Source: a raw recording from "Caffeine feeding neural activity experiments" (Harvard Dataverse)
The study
Five starved, tethered adult female Drosophila were imaged in 4-minute trials before, during and after drinking sucrose alone (one fly) or sucrose with 8 mg/ml (one fly) or 40 mg/ml caffeine (three flies). Controls are the pre-feeding trials and the sucrose-only fly; trials of one fly are repeated measures.

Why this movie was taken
It is one whole post-feeding trial of high-caffeine fly 3 on an air-supported ball, starting 19.5 min after the start of its feeding trial (40 mg/ml caffeine, 8 mg/ml sucrose). It was not chosen for its content and may be uneventful. Top left: two-photon cross-section of the cervical connective, dorsal up (inferred), not motion-corrected; green pan-neuronal GCaMP6f (calcium), magenta tdTomato (anatomy). Axons appear as ellipses; the paired giant fibres lie at the dorsal midline. Top right: GCaMP dF/F, motion-corrected: black 0 or less, blue 40%, red 100%, orange 200%, yellow 300%, white 400% or more; F0 comes from this trial's dim frames, and residual motion can mimic signal, mainly at edges. Bottom: synchronised side camera, head right, time-averaged, so moving parts blur and steps are unresolved. 243 frames, 0.986 s each; 0.48 µm/px across.

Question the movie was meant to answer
Does calcium activity in the connective change during this trial, where and when, and how does it relate to the fly's behaviour?

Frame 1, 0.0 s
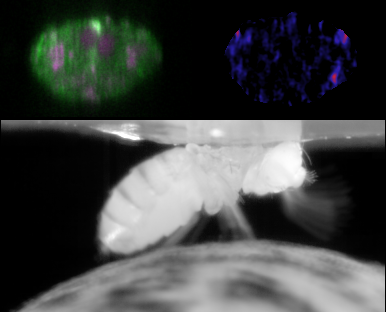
The cervical connective is the fly's neck cable: descending axons carry commands from the brain to the leg, wing and abdominal circuits of the ventral nerve cord, and ascending axons return information about the body's movements and state. Spikes open voltage-gated calcium channels, so GCaMP6f brightens in active axons and then decays over a fraction of a second or longer; each roughly 1 s frame therefore pools many spikes. The trial asks whether this traffic changes about 20 minutes after a high caffeine dose. In other work, caffeine blocks adenosine receptors, inhibits phosphodiesterases and, at high concentrations, releases calcium from internal stores; in flies its wake-promoting effect needs dopamine rather than the one known adenosine receptor (PMC4751479). It could therefore alter calcium with or without a change in firing.

At the start, the fly is active: its forelegs sweep through the air ahead of the head, leaving a broad fan, while other legs reach the ball and the proboscis is tucked away. The abdomen is rounded, perhaps still holding the meal. Most axons nevertheless sit near baseline, with weak, scattered dF/F and a few stronger patches along the lateral margins, where residual motion could contribute. The paired giant fibres, large tdTomato-rich profiles, show no calcium rise, although GCaMP is bright in a small dorsal profile beside them. Foreleg movement is thus occurring without connective-wide activation.

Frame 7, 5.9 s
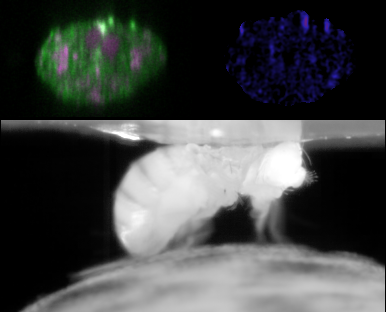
The fly switches from sweeping its forelegs to a bent-abdomen posture with its proboscis out, and a small set of dorsal axons activates around that switch. By about 3 s the foreleg fan in front of the head has largely collapsed toward the ball, while ball and leg blur show that movement continues. GCaMP dF/F then passes 100% in three dorsal profiles: one dorsolateral profile on each side and one between the dorsal midline and one of them. The abdomen curls mainly from 3 to 5 s, drawing its tip forward and down, probably through ventral body-wall muscle contraction, and the rounded tip of the proboscis appears below the head at 4 to 5 s.

These three signals fade over one to two seconds, but a narrow profile beside the dorsal midline rises later and stays elevated, with weaker signal farther lateral. The giant fibres remain quiet, as does most of the connective. These axons could carry descending posture, leg or proboscis commands, or ascending body-movement feedback; one episode cannot separate these. The raw GCaMP profiles also brighten far more than tdTomato does, favouring real local calcium. One such switch does not show a caffeine effect.

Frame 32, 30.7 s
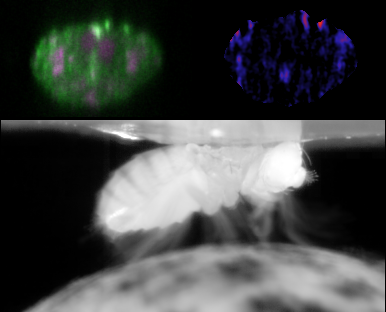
The fly interrupts its curled posture twice, and calcium comes in separate episodes. At 14.8 to 16.8 s the abdomen extends and the forelegs sweep widely with the proboscis tucked, much as at the start; weak, broad dF/F and a dorsal midline patch near 80% at 16.8 s accompany it. By 19 s the abdomen is curled again and the proboscis is out. It reaches far toward the ball at 23.8 s.

The strongest event comes during that curl: at 21.8 s a dorsolateral profile on each side and a third profile between the dorsal midline and one of them all exceed 200% together, with raw GCaMP brightening in the same places. They fall over the next one to two seconds, more slowly on one side, and are gone by 26.7 s. The three also rose together at 3.0 s. This burst needs no visible uncurling, so these axons do not simply report abdominal posture. The connective is near baseline at 9.9 s although the ball is moving, so ball rotation need not recruit many axons.

At 30.7 s the abdomen lifts again as the legs move vigorously and the proboscis is pulled in, probably with ventral muscles relaxing. Dorsal, lateral and deeper midline signals rise, while the giant fibres stay dark. The connective has slid sideways by about 3 µm and blurred, so the edge signals are uncertain.

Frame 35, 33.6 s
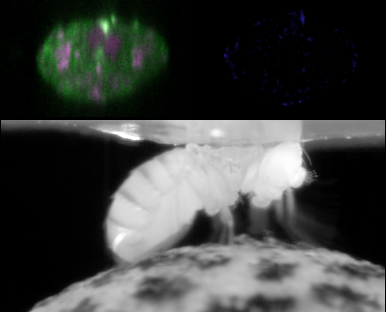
The fly returns to its bent-abdomen posture within about a second, so the extension at 30.7 s was a brief interruption, not a lasting release. By 31.7 s the tip is down near the ball, probably because ventral muscles contract again, and faint streaks behind the abdomen suggest sweeping hindlegs. The ball is nearly still by 33.6 s although the forelegs continue to sweep.

The connective's broader calcium rise collapses with the end of the extension: lateral and deep signals are weak at 31.7 s and nearly gone by 32.7 s. A small dorsal midline patch outlasts them, below about 40% dF/F, and shrinks by 33.6 s; the giant fibres stay quiet. Strong, widespread calcium therefore is not needed to hold the curl or sweep the forelegs. The 30.7 s activity could reflect vigorous whole-body movement, its sensory feedback or a command to re-curl; sampling near 1 Hz cannot order these, and the connective's displacement may have inflated that signal.

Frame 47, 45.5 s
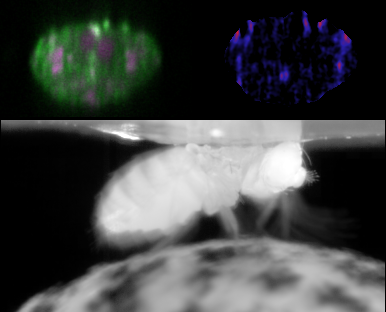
The fly alternates between holding its abdomen curled and lifting it, and both lifts here bring a similar calcium pattern. The abdomen lifts at 36.6 s and is coming down at 37.6 s, stays mostly curled with the proboscis out from 38.6 to 43.5 s, then lifts at 44.5 to 45.5 s as the forelegs sweep. The proboscis is pulled in at each lift. Both lifts bring dF/F in dorsolateral profiles on both sides, along the lateral margins and at a deep midline spot, as at 30.7 s. This recurrence strengthens a link with the movement, probably through ascending body feedback, descending commands or both. The connective slides sideways by about 4 µm during the lifts, so motion could repeat the edge signals; the interior midline spot is harder to explain that way, since tdTomato does not brighten there.

Dorsal midline axons behave differently. A narrow profile reaches about 85% dF/F at 39.6 s while the abdomen is curled, and is weak at 41.6 s despite ball motion, so it does not simply track ball rotation. At 43.5 s a different, broader midline patch is faintly raised, near 40%. Both times faint streaks behind the abdomen suggest hindleg sweeping, perhaps grooming. The giant fibres remain quiet.

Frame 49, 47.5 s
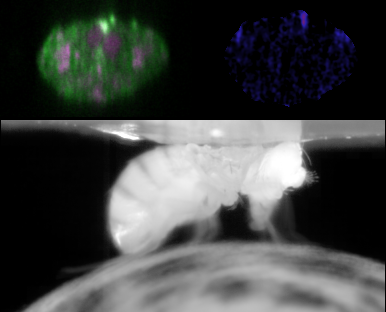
The fly ends the lift by curling its abdomen back over about two seconds and putting its proboscis out again, and the broader calcium rise goes with the lift. By 46.5 s the tip has dropped most of the way and the deep midline spot is gone; only the lateral margins stay near 80%, and these fall to about half by 47.5 s, when the tip is at the ball. The deep signal is thus lost while the abdomen is still moving, which ties it more to the lift or its leg movements than to abdominal movement in general. GCaMP decay and edge motion could explain the lingering margins.

The narrow dorsal midline profile dims at 46.5 s and recovers to about 60% at 47.5 s, as a faint streak behind the abdomen again suggests a moving hindleg. It was also active at 45.5 s without a clear streak, which argues against an exclusive hindleg link. The giant fibres stay quiet, and most axons are near baseline despite pronounced ball motion.

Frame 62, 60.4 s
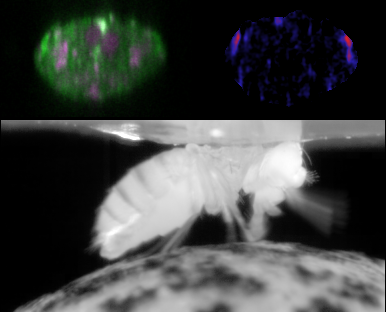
The fly moves from its curled posture through partial lifts to an extended abdomen, recruiting different axon groups at different moments. With the abdomen still curled and the proboscis out, the dorsolateral pair begins to rise at 48.5 s and flares to about 200% dF/F at 49.5 s, together with the narrow midline profile and the third profile between the midline and one member of the pair. Raw GCaMP brightens in the same places, and all are low by 51.5 s despite strong ball motion. As at 21.8 s, this is brief activity without uncurling, probably tied to a leg or proboscis action or a command the side view cannot resolve.

The fly sweeps its forelegs at 54.4 s and lifts partly at 53.4 and 58.4 s without the broad pattern, and the fuller extension at 60.4 s lacks the deep midline spot, so lifting alone does not recruit it. At 60.4 s the ball is nearly still while a foreleg sweeps ahead of the head and the proboscis is fully extended; both lateral margins reach about 100%. Raw brightening favours real calcium, though edge motion remains possible.

The dorsal midline patch is weak at 51.5 s despite faint hindleg streaks and active at 56.4 s without clear ones, weakening the hindleg link. The giant fibres stay quiet.

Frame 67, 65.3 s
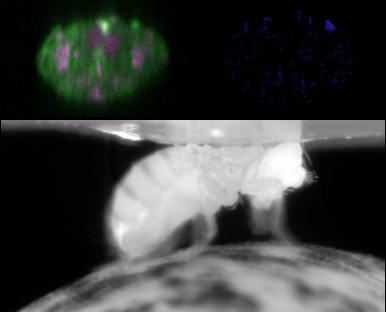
The fly holds its abdomen extended for about three seconds with forelegs sweeping, then puts its forelegs back on the ball, extends its proboscis and curls, and the lateral and dorsal axons join at different times. The lateral margins are already near 100% dF/F as the sweep begins and rise further by 62.3 s, when the ball is nearly still and the visible middle and hind legs look planted. The dorsolateral pair and the third profile beside the dorsal midline were quiet through the first two seconds of sweeping. They flare at 62.3 and 63.3 s, reaching about 200% on one side, as the sweep ends and the proboscis comes out. All fall sharply at 64.3 s as the abdomen starts to move and are near baseline at 65.3 s.

The lateral signal therefore follows this extended, sweeping state better than ball motion, while the dorsal burst falls near its end and resembles those at 21.8 and 49.5 s. Either could be postural or leg feedback, a descending command or both. Foreleg sweeping alone did not recruit them at 33.6 s. The connective shifts by about 3 µm at 62.3 s and blurs at 63.3 s, so the margins may be inflated, but the dorsal profiles brighten far more than tdTomato. The deep midline spot stays absent, so a sustained lift does not require it, and the giant fibres remain quiet.

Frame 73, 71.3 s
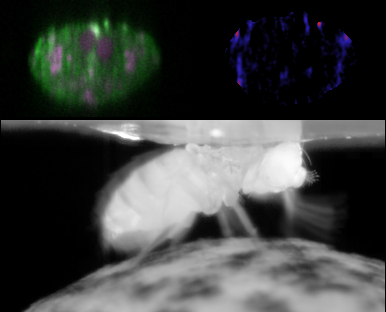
The fly goes from a curled, stepping-like state into another lift with forelegs raised, and axons join in sequence. Through 67.3 s the connective stays near baseline while legs and ball move, and a partial lift at 68.3 s recruits almost nothing, so neither leg movement nor a small lift is sufficient. At 69.3 s, with the abdomen curled again, the narrow dorsal midline profile reaches about 75% dF/F. It was quiet at 66.3 s despite similar faint hindleg streaks, further weakening that link.

As the abdomen extends amid vigorous leg movement at 70.3 s and the proboscis is pulled in, lateral and deep midline signals rise, with weaker dorsolateral ones. By 71.3 s the deep spot has faded but the lateral margins persist, while the forelegs sweep, the other visible legs look planted and the abdomen blurs between positions. Deep axons may thus mark the transition and lateral ones the forelegs-raised state, as feedback or command. The connective has slid sideways by about 3 to 4 µm at both moments, leaving edge signals uncertain; the giant fibres stay quiet.

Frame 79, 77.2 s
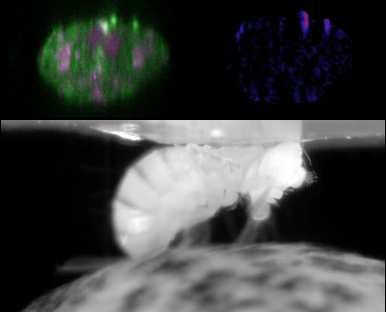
The fly ends its forelegs-raised bout with a brief abdominal lift, then curls, and the axons switch from a broad pattern to a restricted dorsal one. At 72.2 s the dorsal and lateral margins still locally pass 100% dF/F, but by 73.2 s they are near baseline although the forelegs keep sweeping and the abdomen stays partly extended. The suggestion that lateral axons mark the forelegs-raised state was therefore too strong.

At 75.2 s the abdomen lifts further while the legs and ball move vigorously. Lateral, dorsal and deep midline signals return, then collapse by 76.2 s as the tip drops. The deep spot's reappearance supports a link to vigorous lifting, as feedback or command, although motion could inflate the margins.

With the abdomen tightly curled at 77.2 s, a profile beside the dorsal midline and another farther lateral on the same side rise, the first locally near 100%, and both brighten in raw GCaMP. Hindleg streaks appear at 76.2 s without them, so hindleg movement alone is insufficient. The giant fibres stay quiet.

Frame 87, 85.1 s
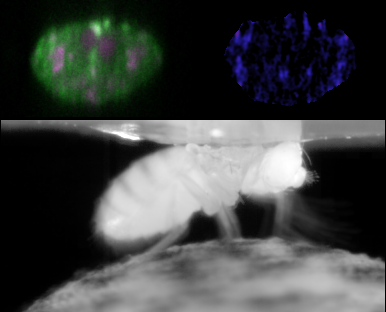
The fly stays mostly curled, then lifts its abdomen into another forelegs-raised posture, and the axons respond selectively. The dorsal signals from 77.2 s halve within a second. Vigorous leg movement at 79.2 s brings a weaker version of the broad lateral and deep midline pattern with little abdominal lift, and a partial lift at 80.2 s brings mainly lateral-margin signal, so these axons follow the legs or the connective's displacement more than the abdomen. The connective is near baseline at 81.2 and 82.1 s despite ball motion and faint hindleg streaks.

At 83.1 s, with the abdomen curled, the proboscis out and hindleg streaks behind the abdomen, the narrow dorsal midline profile alone reaches about 100%. A second later, as the abdomen lifts and the legs blur, it has dimmed and a lateral profile has joined it. The two were active together at 77.2 s, but here one leads, so they need not share all their input.

By 85.1 s the abdomen is extended, the visible middle and hind legs look planted, the forelegs sweep and the proboscis is tucked. Calcium is broader but mostly below about 50%, far weaker than in this posture at 62.3 s, so posture alone does not set recruitment. The connective has shifted by about 3 µm and blurred, so some of this rise may be motion. The giant fibres stay quiet.

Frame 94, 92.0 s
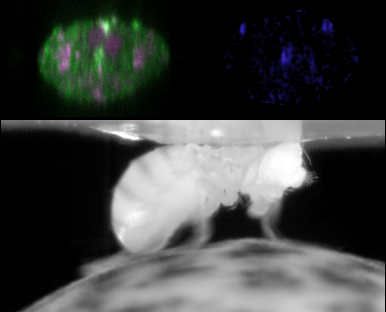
The fly ends its forelegs-raised bout and pauses on the ball, and a dorsolateral axon pair fires strongly, followed by an interior midline bundle that stays active longer. At 87.1 s, with the abdomen coming down and the forelegs still sweeping, the connective is near baseline. By 89.1 s the forelegs are on the ball, which has almost stopped, and the proboscis is out. The dorsolateral pair then reaches about 170 to 210% dF/F, and the third profile between the dorsal midline and one member of the pair exceeds 200%, as in earlier bursts. These fade over the next three seconds, more slowly on one side.

A midline bundle just below the giant fibres rises to nearly 80% at 90.1 s and is still near 50% at 92.0 s, when the abdomen is tightly curled and the ball moves again. It had stayed near baseline until now. It lies about 9 µm dorsal to the deep spot seen during lifts, so it is a different group. A fall this slow outlasts ordinary GCaMP6f decay, suggesting continued firing or slowly cleared calcium.

Raw GCaMP brightens in the same discrete profiles while tdTomato changes little, favouring real calcium over motion. The pair could carry a stopping or stance command, or leg-load feedback. The giant fibres stay quiet.

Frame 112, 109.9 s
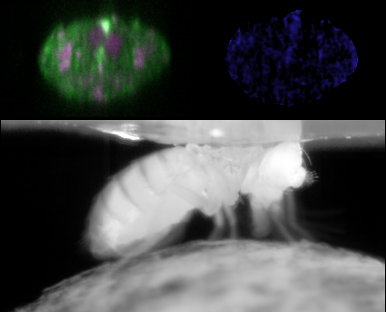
The fly keeps its abdomen curled and its proboscis mostly out for most of this interval while its legs work on the ball, and only small axon groups respond. At 95.0 s the narrow profile just to one side of the dorsal midline reaches about 95% dF/F, and its raw GCaMP brightens too; it is weak by 98.0 s. At 100.9 s a neighbouring profile closer to the midline rises modestly as hindleg streaks appear behind the abdomen. Similar streaks at 106.9 s come with almost no dorsal signal, so these axons do not report hindleg sweeping reliably. The two profiles peaking separately suggests that the dorsal midline "patch" contains axons with different inputs.

The interior midline bundle that rose at 90.1 s declines over about ten seconds but settles slightly above its earlier level, at roughly 10 to 15% dF/F instead of almost zero. This could be low continued firing or raised resting calcium.

By 109.9 s the abdomen has extended backward, its tip still low, as the forelegs sweep. Calcium is weak and diffuse across the connective, with no strong discrete profile. This could be slight broad recruitment, or a small shift in position or focus. The giant fibres stay quiet.

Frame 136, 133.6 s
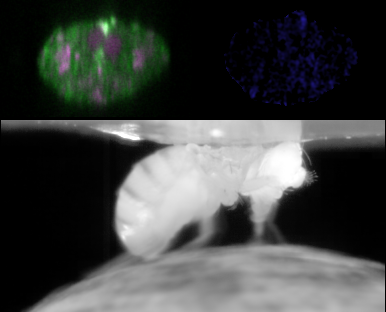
The fly alternates between a curled abdomen and brief leg-driven episodes, and three calcium events break an otherwise quiet connective. At 112.8 s, with the abdomen curled and the forelegs on the ball, the dorsolateral pair and the third profile beside the midline rise together, to about 120% dF/F on one side. At 115.8 s the legs move vigorously, the proboscis is pulled in and the abdomen lifts partly; lateral, deep midline and narrow dorsal midline signals rise and are mostly gone by 117.8 s. The connective slides about 3 µm at that moment, so its edge signals are uncertain.

At 125.7 s the abdomen partly extends and the forelegs sweep vigorously with the proboscis still out, yet almost no axons respond, so this combination need not recruit them. At 128.7 s the broad pattern with the deep spot returns with the proboscis tucked although the abdomen stays fairly curled, so it does not require a lift.

One second later, with the proboscis out again, the dorsolateral pair reaches about 185 to 260% and the third profile about 300%, and the narrow midline profile joins them. All brighten in raw GCaMP while deeper axons stay quiet, favouring real local firing. The ball is moving, which weakens the stopping-command idea from 89.1 s. By 133.6 s these signals have faded with the curl unchanged. The giant fibres stay quiet throughout.

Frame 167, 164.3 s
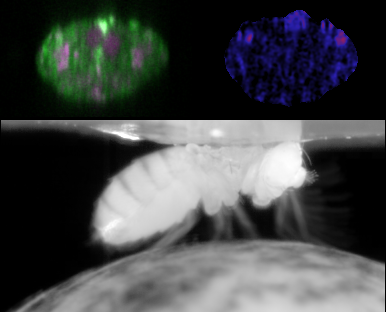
The fly keeps its abdomen curled and its proboscis mostly out for most of this interval, then extends the abdomen and sweeps its forelegs, and its strongest dorsal bursts come during the curl. At 145.5 to 146.5 s and again at 161.3 s the dorsolateral pair and the third profile between it and the midline rise together, to about 180 to 270% dF/F on the stronger side. Raw GCaMP brightens with them while tdTomato changes little, and they fade over about two seconds. The abdomen hardly moves at their peaks, so these bursts do not depend on lifting.

Between them the narrow midline profile acts alone: about 85% at 143.5 s, low at 148.5 s, and just over 100% at 153.4 s. The ball is blurred at some of these moments and sharper at others, so this axon or small bundle does not simply follow ball speed. At 149.4 s vigorous leg movement with the proboscis tucked brings the broad lateral and deep pattern again, as the connective slides by more than 2 µm.

With the abdomen extended at 164.3 s, a profile just below the dorsolateral one on each side reaches about 75%, and a broader midline patch rises. The pair itself is already fading from its burst three seconds earlier. The giant fibres and deep midline axons are quiet then.

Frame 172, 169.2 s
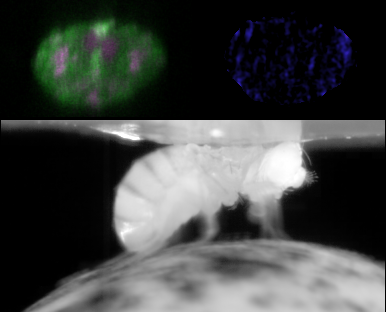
The fly holds its abdomen extended with forelegs sweeping for about three seconds, but its axons fall quiet before that posture ends. At 165.3 s the ball has almost stopped and the visible middle and hind legs look planted. The lateral profiles have dropped to about 50 to 60% dF/F, and a broad dorsal midline patch persists, then fades by 166.3 s while the forelegs still sweep widely and the proboscis is fully pulled in.

Calcium therefore accompanies entry into this posture, when the legs and ball were still moving at 164.3 s, better than its maintenance. The axons probably carry a transient command or feedback from the leg and body adjustment, with GCaMP decay prolonging the midline signal. The longer activity at 62.3 to 63.3 s shows that this brief time course is not fixed.

The ball moves again at 167.3 s, and the abdomen curls mainly from 167.3 to 169.2 s as the forelegs return to the ball and the proboscis comes out. No strong discrete profile accompanies the curl; weak lateral-margin signals could be motion, since the connective is displaced by up to 3 µm. The giant fibres stay quiet.

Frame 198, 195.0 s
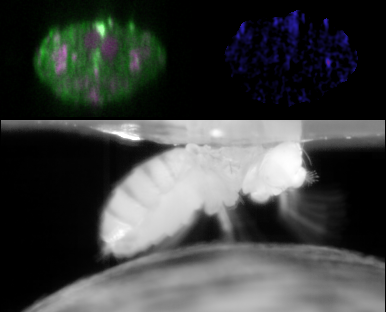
The fly works its legs on the ball with its abdomen mostly curled and its proboscis out, then partly extends the abdomen and sweeps its forelegs, while dorsal axon groups activate moderately and at different times. The narrow profile beside the dorsal midline locally reaches about 80 to 85% dF/F at 173.2 and 182.1 s, in raw GCaMP too, yet is near baseline at 186.1 s in a similar posture. At 178.1 s, as the legs move vigorously and the abdomen loosens slightly, a broader midline patch reaches about 70% instead, with weak dF/F across the connective.

The dorsolateral pair rises weakly, to about 50%, around 175 and 183 s and to about 80 to 100% at 191.0 s. Each time the third profile between the midline and one member of the pair rises with it, more weakly, while the narrow profile is low at 191.0 s. The pair therefore seems to share drive with that third profile rather than with the narrow one. The pair fires during the curl with the ball moving, again weakening a stopping role.

At 195.0 s extension and vigorous sweeping bring only weak dorsal signals and one small interior lateral spot near 60%. Entry into this posture may therefore recruit little calcium, though a brief peak could fall between these samples. The giant fibres stay quiet.

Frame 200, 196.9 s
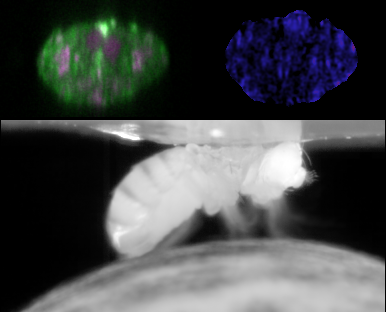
The fly ends its foreleg-sweeping bout and curls its abdomen again over about two seconds, and a dorsal midline axon group activates as the switch begins. At 196.0 s the foreleg fan thins and the legs move toward the ball, while the abdominal tip starts forward, probably drawn by ventral muscles. The proboscis extends below the head at the same moment, its rounded tip visible, and is mostly withdrawn by 196.9 s. A broad midline patch then reaches about 75% dF/F, without the narrow midline profile or the dorsolateral pair.

By 196.9 s the patch has weakened although the curl is still deepening, so these axons do not simply report the curled posture. They could carry a transient command or feedback from the leg, body or proboscis movement; in other work some ascending axons are active during trains of proboscis extensions (PMC10076225). The curl at 167.3 to 169.2 s lacked such a rise, and the proboscis was often out without one, so neither link is fixed. A small interior lateral spot fades too, leaving weak, diffuse dF/F that could be slight recruitment or displacement. The giant fibres stay quiet.

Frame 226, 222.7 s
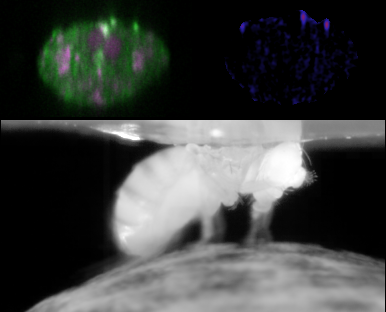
The fly alternates between a curled abdomen and partial extensions while its legs stay active, and dorsal axons fire in both postures. At 198.9 s, with the abdomen curled and the proboscis out, comes one of the strongest bursts: the dorsolateral pair reaches about 170 to 270% dF/F and the third profile beside the midline about 325%, with the narrow midline profile joining. All are near baseline by 200.9 s. At 202.9 to 203.9 s the narrow profile rises alone, then the legs move vigorously with the proboscis tucked, the connective slides by about 3 µm, and lateral and deep midline signals appear with little abdominal lift.

By 205.9 s, as the abdomen loosens, the forelegs sweep and the proboscis reappears, the pair and the third profile again reach about 170 to 270%, in raw GCaMP too. The gap between these bursts is only seven seconds. All are weak by 209.8 s.

From 210.8 to 212.8 s, and again at 222.7 s, the pair rises to about 50 to 115% with the third profile weak or silent; the narrow profile joins at 222.7 s. The coupling is therefore strong in large bursts but not obligatory. At 218.7 s extension with sweeping and a fully extended proboscis brings only weak, diffuse dF/F, so neither movement is sufficient. The giant fibres and most deeper axons stay quiet.

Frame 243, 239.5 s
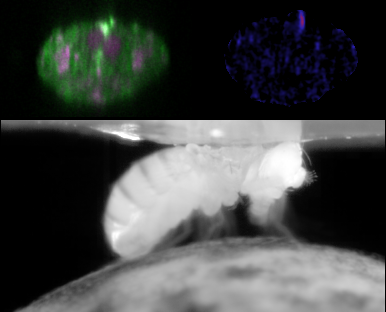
The fly pauses, briefly extends its abdomen with forelegs sweeping, then resumes leg movement in a looser curl, recruiting different axon groups. At 225.6 s the ball is nearly still and faint hindleg streaks appear, yet the connective is near baseline, so neither a stop nor hindleg sweeping is enough. A second later the ball moves again and the dorsolateral pair and third midline-side profile rise together to about 80 to 105% dF/F. At 228.6 s the extension brings a broad dorsal midline patch near 60% and one interior lateral spot near 75%, with weak signal elsewhere. A similar spot appeared with sweeping at 195.0 s, suggesting a link, although the connective has shifted slightly.

The narrow midline profile then peaks near 90% at 230.6 s, with the abdomen curled, and again at about 75% at 239.5 s, both times without the pair.

Across the trial, calcium came in brief, mainly dorsal bursts, often near posture or leg changes but not reliably, probably mixing commands and feedback. The exception was the midline bundle below the giant fibres, which rose at 90.1 s and stayed slightly elevated. The proboscis was out for much of the trial and tucked during many foreleg sweeps and lifts. The giant fibres stayed quiet. This trial alone cannot show a caffeine effect.

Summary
The cervical connective carries descending commands from the brain to the nerve cord and ascending feedback about the body. Its axons brighten with GCaMP6f when spikes let calcium in. The fly stayed active, alternating between a curled abdomen with legs working on the ball and an extended abdomen with forelegs sweeping, sometimes over apparently planted middle and hind legs (62.3, 165.3 s). Its proboscis was out for much of the trial and was pulled in during many sweeps and lifts (0, 15.8, 62.3, 87.1, 166.3 s).

Most axons stayed near baseline. The strongest events were eleven bursts of one to a few seconds in which a dorsolateral profile on each side and a third profile between the dorsal midline and one of them rose together (3.0, 21.8, 49.5, 62.3, 89.1, 112.8, 129.6, 146.5, 161.3, 198.9, 205.9 s), 7 to 38 s apart. A narrow profile beside the dorsal midline often acted separately (39.6, 83.1, 153.4, 239.5 s). Broader lateral and deep midline signals came with vigorous leg movement (30.7, 45.5, 75.2, 115.8, 128.7, 203.9 s), always as the connective slid sideways by 2 to 4 µm. The giant fibres showed no clear rise.

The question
The movie answers this partly. Calcium does change, locally and briefly, mainly in dorsal and dorsolateral axons. In the large bursts GCaMP rises by about 110 to 250% in the dorsolateral profile while tdTomato there changes by less than 50%, which supports real activity. One change lasts: a midline bundle just below the giant fibres rises at 90.1 s, decays over about ten seconds and stays slightly elevated to the end (about 3% dF/F before, about 15% after), with little tdTomato change. A slow focus change there cannot be fully excluded.

The link to behaviour is loose. Bursts occur with the abdomen curled (21.8, 129.6, 198.9 s) or extended (62.3 s), with the ball nearly stopped (89.1 s) or moving (129.6 s), and the connective is nearly silent during vigorous sweeping at 125.7 s. The burst axons do not follow posture, sweeping, ball blur or proboscis position consistently. The lateral and deep pattern follows leg movement and connective displacement better than abdominal lifting, since it also occurs with little lift (79.2, 128.7, 203.9 s); motion weakens its edge signals. Sampling near 1 Hz cannot order command and feedback. A caffeine effect cannot be judged from this trial alone: dorsal bursts also occur in a sucrose-only fly, and large calcium events and proboscis extension in another fly before feeding.

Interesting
1. The dorsolateral pair and the third profile rise together in every large burst, while the narrow midline profile joins only sometimes. Their coupling weakens in smaller events (211.8 s). Shared bilateral drive is possible; I am confident of the co-activation, not of its cause. Cell-type-specific GCaMP with faster imaging and leg and proboscis tracking could test it.

2. The proboscis is out for long stretches although no food is visible, and it is tucked during many sweeps and lifts. Flies also extend it spontaneously at rest, and some ascending neurons report trains of extensions (PMC10076225). Here it could reflect lingering feeding drive, the meal, caffeine or ball contact. I am confident of the posture, not of its reason. The same fly's pre-feeding trials would help.

3. One midline bundle changes at 90.1 s and does not fully return, with the giant fibres beside it quiet. Continued firing and raised resting calcium are both possible, and caffeine-driven store release is only a guess. Dose-matched trials and blocking internal calcium release could test it.

